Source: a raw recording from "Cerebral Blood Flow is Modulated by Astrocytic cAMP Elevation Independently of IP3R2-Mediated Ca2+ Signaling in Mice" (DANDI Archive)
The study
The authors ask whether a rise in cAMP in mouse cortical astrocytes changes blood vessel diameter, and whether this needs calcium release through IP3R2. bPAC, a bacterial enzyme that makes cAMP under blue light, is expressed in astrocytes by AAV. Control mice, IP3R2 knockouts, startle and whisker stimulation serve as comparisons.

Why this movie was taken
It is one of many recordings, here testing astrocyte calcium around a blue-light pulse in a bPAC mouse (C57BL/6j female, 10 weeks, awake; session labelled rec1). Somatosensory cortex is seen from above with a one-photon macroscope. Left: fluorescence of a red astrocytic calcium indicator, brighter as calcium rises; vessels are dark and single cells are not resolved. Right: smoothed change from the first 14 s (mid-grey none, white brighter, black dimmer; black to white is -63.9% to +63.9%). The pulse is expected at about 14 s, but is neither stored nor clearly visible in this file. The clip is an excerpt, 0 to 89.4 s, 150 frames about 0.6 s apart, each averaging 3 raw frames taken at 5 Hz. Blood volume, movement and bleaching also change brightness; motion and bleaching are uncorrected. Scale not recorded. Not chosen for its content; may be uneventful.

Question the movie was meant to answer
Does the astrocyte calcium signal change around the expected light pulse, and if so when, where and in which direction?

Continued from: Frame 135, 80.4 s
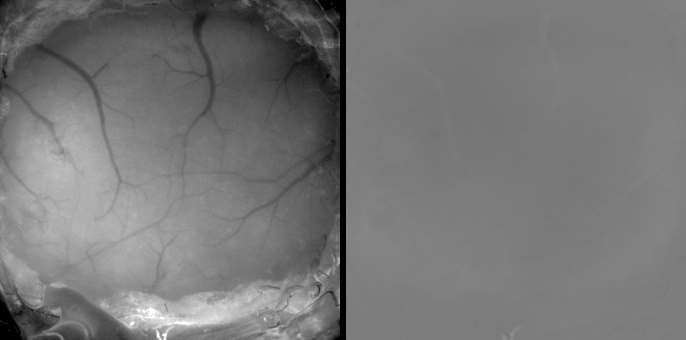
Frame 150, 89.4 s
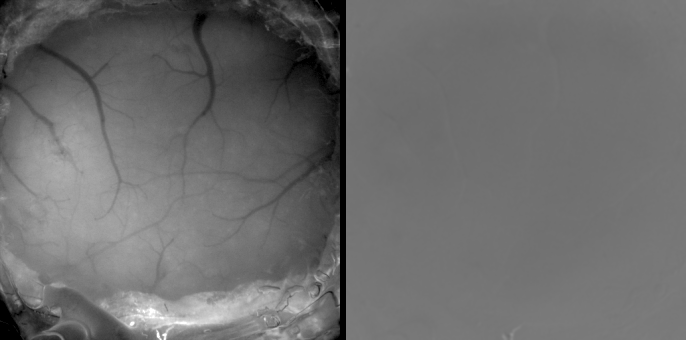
The astrocytes probably produce one more brief calcium fluctuation and end at a signal level as low as any since the expected pulse. The central cortex keeps slipping to about 8% below the baseline mean at 83.4 s, recovers to about the mean by 86.4 to 87 s, then sinks to about 8% below it by 89.4 s, with no spreading front. The bright pial vessel traces strengthen with the rise and fade with the fall without visible width change, so a small blood change may account for some of it.

The margins lose their lead over the centre, leaving a nearly even dimming that includes the rim, by 3 to 6%. Bleaching or a lamp change therefore probably adds to any calcium undershoot.

No lasting rise from the light remains. Its main effect was a window-wide increase peaking 1 to 2 s after the expected pulse, then a slow tail. The increase, about four times the first spontaneous peak, has no counterpart in two control recordings given a timed 1 s pulse, where only the brief leak appears. That favours bPAC-made cAMP over startle or a direct effect of blue light on the indicator, although this recording alone cannot show the step from cAMP to calcium.

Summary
Astrocytes tile the cortex and wrap its vessels. Their calcium is set by release from internal stores against clearance by pumps. Here the labelled network mostly acted as one, with no travelling front, though the dim side of the window often peaked up to about 1 s late.

A probably spontaneous rise began by 3.0 s, peaked at 4.2 to 4.8 s about 13% above baseline centrally, and sank to 7.5% below by 11 s. At 14.4 s the whole field, including rim, jumped by 11 to 17 points, probably mostly from leaked blue light. Indicator-bearing cortex then climbed steeply to about 53% centrally at 15.6 to 16.2 s, about 60% at the far margin and beyond the map's 64% limit on the bright side. It fell to about 13% centrally by 20.4 s, leaving a slow tail that was gone by 67.8 s. Smaller rises of 7 to 9 points recurred near 28, 49, 60, 76 and 86 s, probably from arousal or movement. By 89.4 s the signal was about 8% below baseline, bleaching perhaps contributing. Pial vessels showed no width change visible by eye, only shifts of a few percent.

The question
Mostly answered. The signal clearly increases at the expected pulse: it is low at 13.8 s, jumps at 14.4 s, and peaks at 15.6 to 16.2 s across most of the cortex. The bright side and far margin respond most. Most of the rise is lost by 20.4 s, and none clearly remains at 89.4 s.

Calcium probably accounts for most of it after 14.4 s, because the growth favours cortex over rim. In two control recordings with a timed 1 s pulse the jump is brief, gone by 15.6 s, and no rise follows, although the astrocytes there do show spontaneous rises. Three other bPAC recordings all rise as here. This makes startle and a direct effect of blue light on the indicator unlikely as main causes and favours bPAC-made cAMP. The controls are other mice, and this movie reports neither cAMP nor IP3R2.

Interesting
1. Two small patches on the bright side respond weakly, and two more faintly so near the far margin. They could be virus injection sites with damaged or reactive astrocytes, ringed by high expression. The first two patches are clear; this explanation is a moderate-confidence guess. Histology for GFAP, bPAC and indicator, aligned to the vessel map, would test it.

2. Small rises recur without light, and those near 4.8 and 76 s are followed by dips. After the pulse, the rises near 28, 49 and 76 s are largest on the dim side, unlike the light response. Shared noradrenergic drive and then partly emptied stores could explain this. I am fairly sure of the rises, less of the dips. Pupil and movement tracking, a noradrenaline sensor, adrenergic blockers and haemodynamic correction would help.

3. Wide pial vessels are dark traces during the large response but bright in the later small rises. Smaller signal gain over blood explains the dark traces. At 49 s two wide vessels narrow by 2 to 4% while a fine vessel tree darkens, which defocus cannot explain; blood leaving large veins at movement onset (PMC11931294) could. Confidence in a small blood shift is moderate, in vessel type low. Reflectance imaging and two-photon diameter measurements would test it.

